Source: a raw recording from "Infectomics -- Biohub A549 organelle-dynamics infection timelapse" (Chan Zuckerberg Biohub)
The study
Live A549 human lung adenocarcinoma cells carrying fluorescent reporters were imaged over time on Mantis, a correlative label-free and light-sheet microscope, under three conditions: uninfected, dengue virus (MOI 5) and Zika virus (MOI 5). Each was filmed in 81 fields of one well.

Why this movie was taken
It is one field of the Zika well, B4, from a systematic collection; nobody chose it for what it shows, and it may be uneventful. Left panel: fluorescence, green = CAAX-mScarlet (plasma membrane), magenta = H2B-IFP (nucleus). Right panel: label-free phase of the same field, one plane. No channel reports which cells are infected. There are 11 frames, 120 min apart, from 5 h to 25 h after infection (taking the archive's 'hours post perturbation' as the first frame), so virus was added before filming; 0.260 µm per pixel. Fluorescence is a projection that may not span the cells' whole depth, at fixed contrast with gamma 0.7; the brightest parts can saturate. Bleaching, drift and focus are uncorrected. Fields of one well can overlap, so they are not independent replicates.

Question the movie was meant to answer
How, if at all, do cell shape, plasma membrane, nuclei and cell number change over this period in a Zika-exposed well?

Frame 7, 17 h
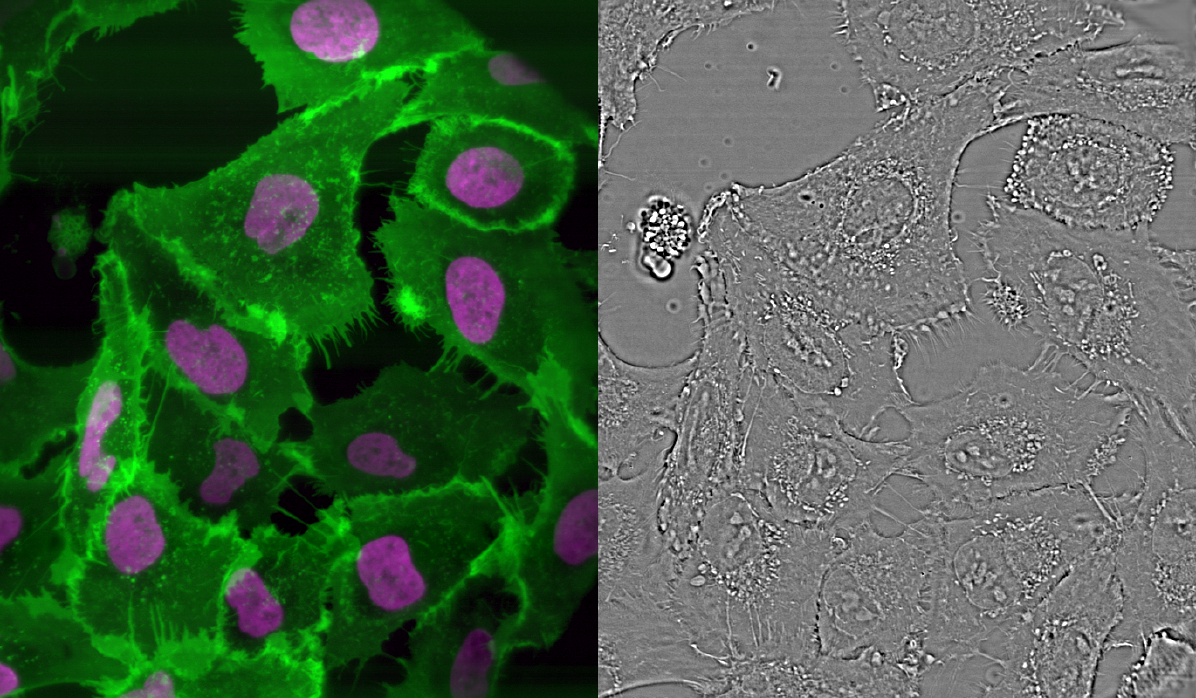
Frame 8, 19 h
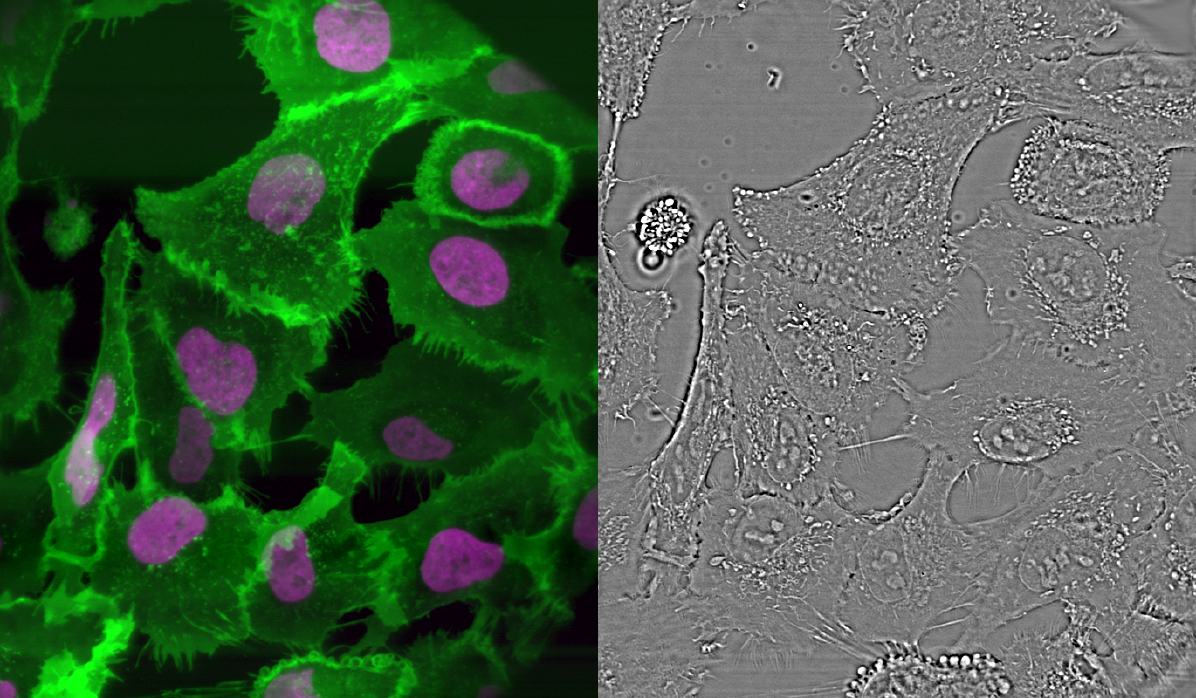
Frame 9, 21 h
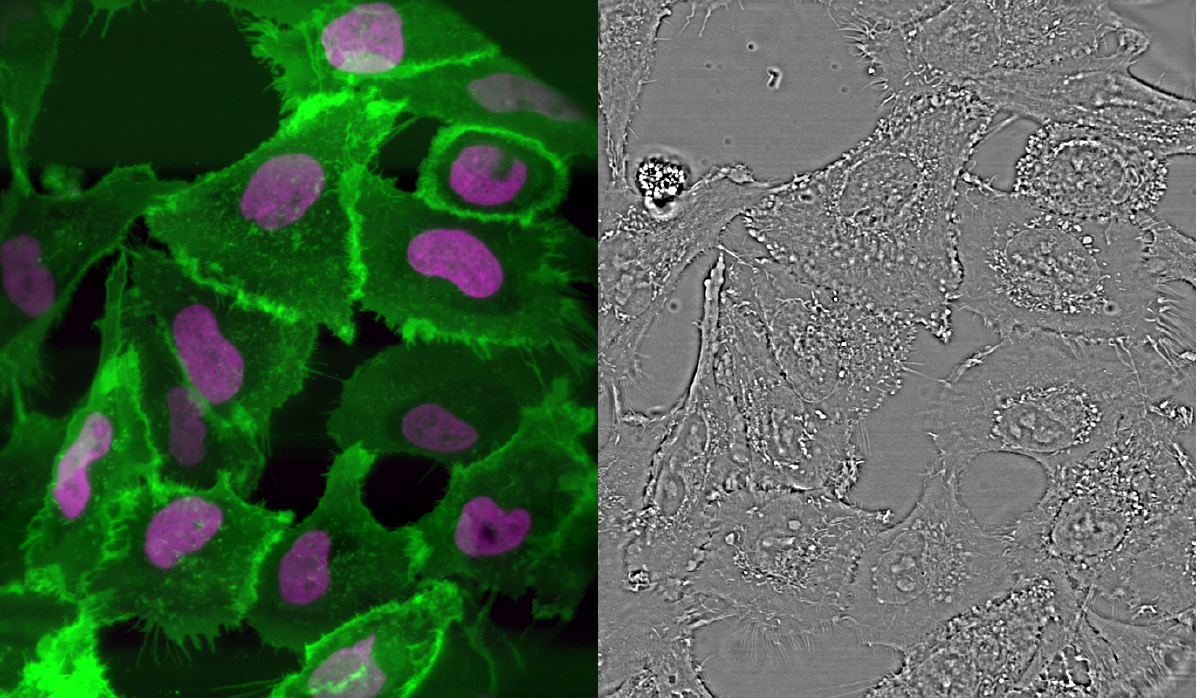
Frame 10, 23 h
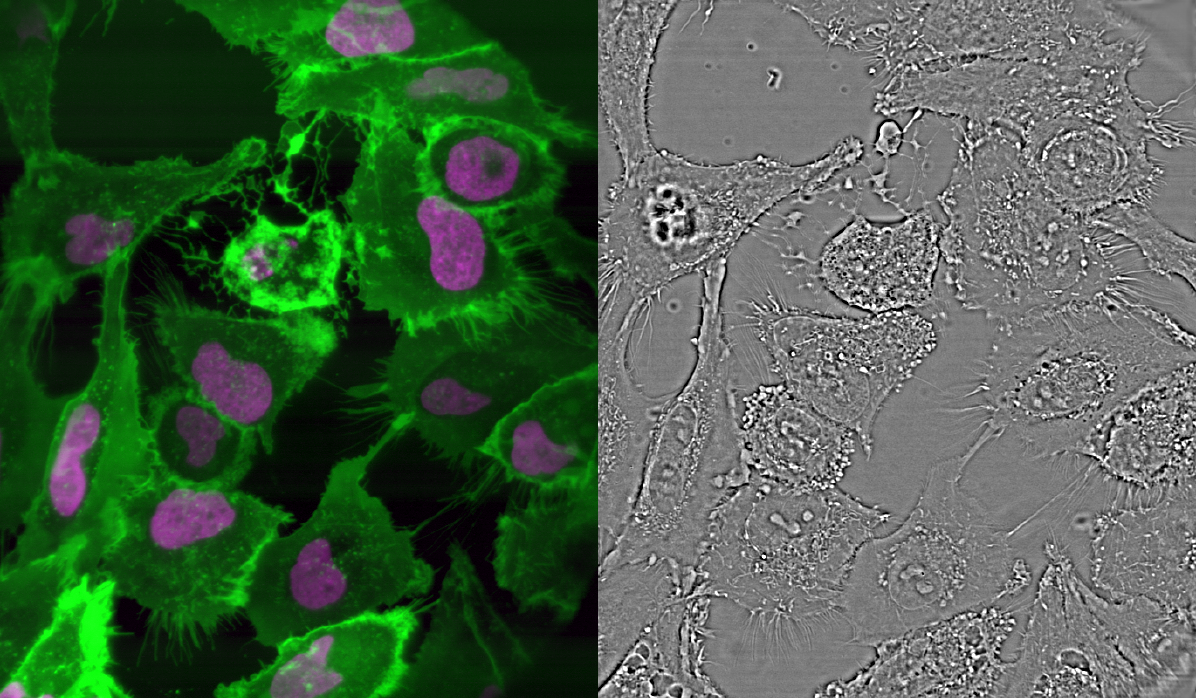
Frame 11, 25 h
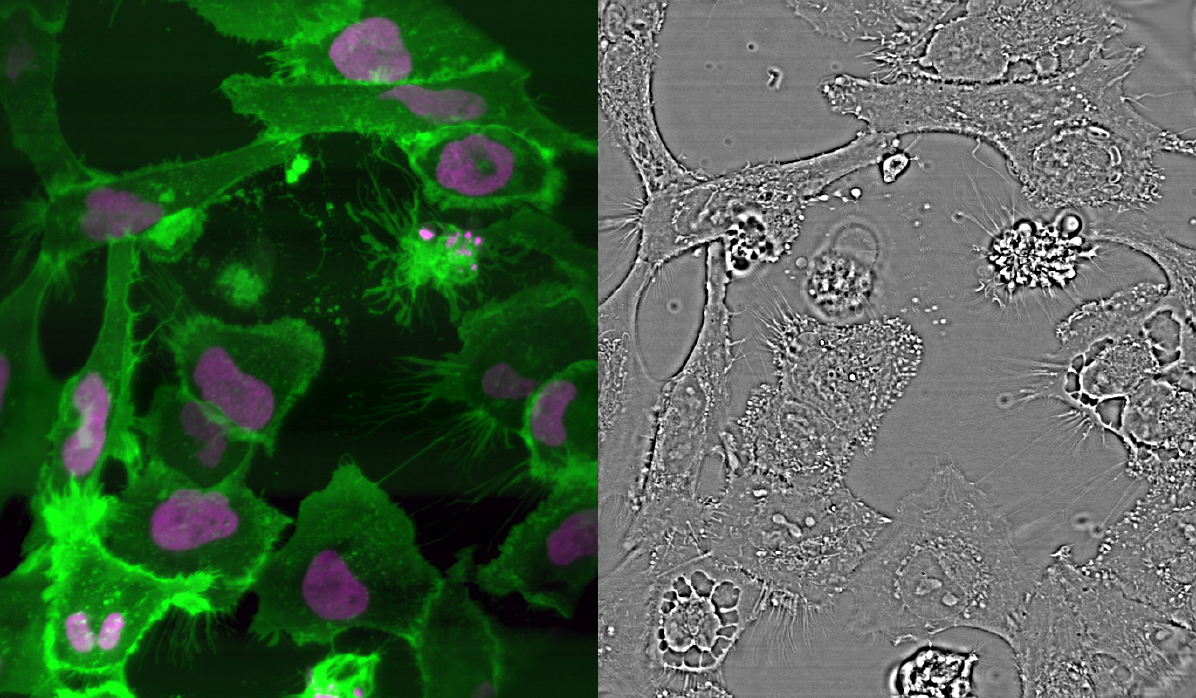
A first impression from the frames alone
Large clear vacuoles ring the nuclear region of cells that are still attached. Seen: phase-clear, sharply bounded compartments appear in an edge cell at 21 h, in the lower-left cell at 23 h, and by 25 h encircle or border nuclei in several attached cells. The notes record none in three uninfected fields. Known: Zika can cause ER-derived vacuolation and paraptosis-like death (cited in the notes). Inference: this may be swollen ER, but swollen endosomes or macropinosomes look the same in one phase plane.

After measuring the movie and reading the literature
Large clear vacuoles around nuclei, one Zika field
In one of three Zika-exposed fields checked, three or four of about 14 attached lung cells had large clear bubbles around the nucleus about a day after infection; this resembles swelling already described for Zika, but nothing here shows which cells are infected or which organelle swells.

No marker of infection, ER or fluid uptake exists in these data and no blind count was made, so the cause and the swollen organelle are untested. The one test that could be run, repetition, went against a well-wide Zika effect: 0 of 2 other Zika fields show the sign.

What is seen is real. At 25 h, 3 clear and 1 mild of about 14 attached cells contain large, smooth, sharply bounded compartments beside the nucleus. The lower-left cell has a closed wreath of about 14 around its nuclear region and a granular mass. Clean ones are 2.4-5.9 µm across, with rims at grey 192 and lumens at 86 against a field median of 123. Two adjoining right-hand cells have a partial wreath. Onset is earlier than reported: a compartment in a lower-edge cell at 19 h, clear ones by 21 h; none seen from 5 to 17 h.

Raw-data handling is unlikely to have produced it. The phase panel is one reconstructed plane, not a projection, and drift and panel misregistration are at most 1 px. Reconstruction can exaggerate rims, and one plane can miss vacuoles elsewhere in depth, so absence in other fields is weaker than presence here. Frames 2 h apart hide how vacuoles form. The CAAX panel is a projection, so missing rings do not exclude a plasma-membrane origin.

Two uninfected fields and one dengue field also lack clusters, though single vesicles occur in a Zika and the dengue field. One of three Zika fields against none of two controls does not establish dependence on Zika. The automatic detector gave similar 25 h counts in all three Zika fields (10, 9, 7), mostly from dead cells where inspected.

Swollen ER in infected cells remains most likely, about 55%, because ZIKV is reported to cause ER-derived vacuolation, and in A549 viral vesicles gather beside the nucleus by 24 h. Against it, the granular zones and notched nuclei are not specific, and the CAAX rim in the lower-left cell is slightly raised (1.12 against 1.00 ± 0.08) though not in the right cells (1.20 against 1.17 ± 0.10). Macropinosome or endolysosome swelling is the main rival, since K-Ras mutant A549 can make such vacuoles under stress. No vacuolated cell was followed to death, so paraptosis is not shown.

The nearest known work I opened is the review PMC6971992; the original, Monel et al. 2017, was not available. What is left as new is the cell line and label-free view, in a few cells. A blind count over all 243 fields with ER, uptake and viral-antigen labels would settle it.

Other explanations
1. Swollen macropinosomes or endolysosomes (methuosis-like), from infection or stress: about 28%. For: K-Ras mutant A549 forms phase-visible, tracer-filled macropinocytic vacuoles under chemical stress; CAAX puncta and a rim ratio at the 97th percentile of shifts in the lower-left cell. Against: no clear CAAX rings; not raised in the right cells.
2. Infection-independent stress (light dose, low density, sporadic vacuolation): about 14%. For: two other Zika fields lack it and this field looks sparser than the controls. Against: none seen in two uninfected fields, a small sample not matched for density.
3. Imaging artefact: about 3%. Against: sharp closed rims, seen at two or three time points, registered within 1 px. The largest right-hand region could still be a gap or fold.

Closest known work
Nearest opened: PMC6971992 (passages), a review: ER-derived vacuoles in ZIKV-infected cells by time-lapse and EM, ending in paraptosis-like death, blocked by PI3K/Akt inhibition and not by zVAD. Same: large vacuoles after ZIKV, followed over time. Differs: there the origin is tested. Left as new: only A549, label-free, with a membrane and nuclear reporter, in a few cells of one field.
Original: Monel et al. 2017 EMBO J (PMC5470047), not in the open collection; known only through papers citing it. HeLa, fibroblasts and astrocytes, according to PMC9555206.
PMC7508361 (passages): human myoblasts, strong vacuolation by EM at 48 h, caspase-independent. Differs: cell type, time, fixed.
PMC9555206 (passages): neural progenitors, vacuoles increase by 72 h. Differs: cell type, EM.
PMC13288479 (passages): ZIKV and West Nile virus in A549, one-sided perinuclear vesicle cluster by about 24 h. Same cell line and time; the word search returned no passage on vacuoles.
PMC10754076 (passages): ZIKV gathers ER into perinuclear replication compartments, live imaging; no passage on vacuoles returned.
PMC9267113 (passages): A549 methuosis by Jaspine B, macropinocytic vacuoles in phase, no virus; supports the main rival.

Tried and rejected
Automatic detector of enclosed dark compartments, all 66 frames. At 25 h, strict threshold: 10 here, 9 and 7 in the other Zika fields, 0 and 0 uninfected, 2 dengue. Loose threshold: 20 here, 13 and 20, 9 and 6, 6. So it does not set this field apart from the other Zika fields, and some hits here are dead cells. The 16 outside hits inspected were dead, blebbing or rounded cells, granular texture, cell edges and single vesicles. It also missed the right-hand small compartments, so it cannot replace a count.
The CAAX ratio failed from a mask error, was redone, and is inconclusive.
Not done: blind count; two other Zika fields and one uninfected field (five-movie limit); the other frames of the opened movies by eye; following a vacuolated cell to death.
Searches for an A549 ZIKV vacuolation paper found none; that is not proof of absence.

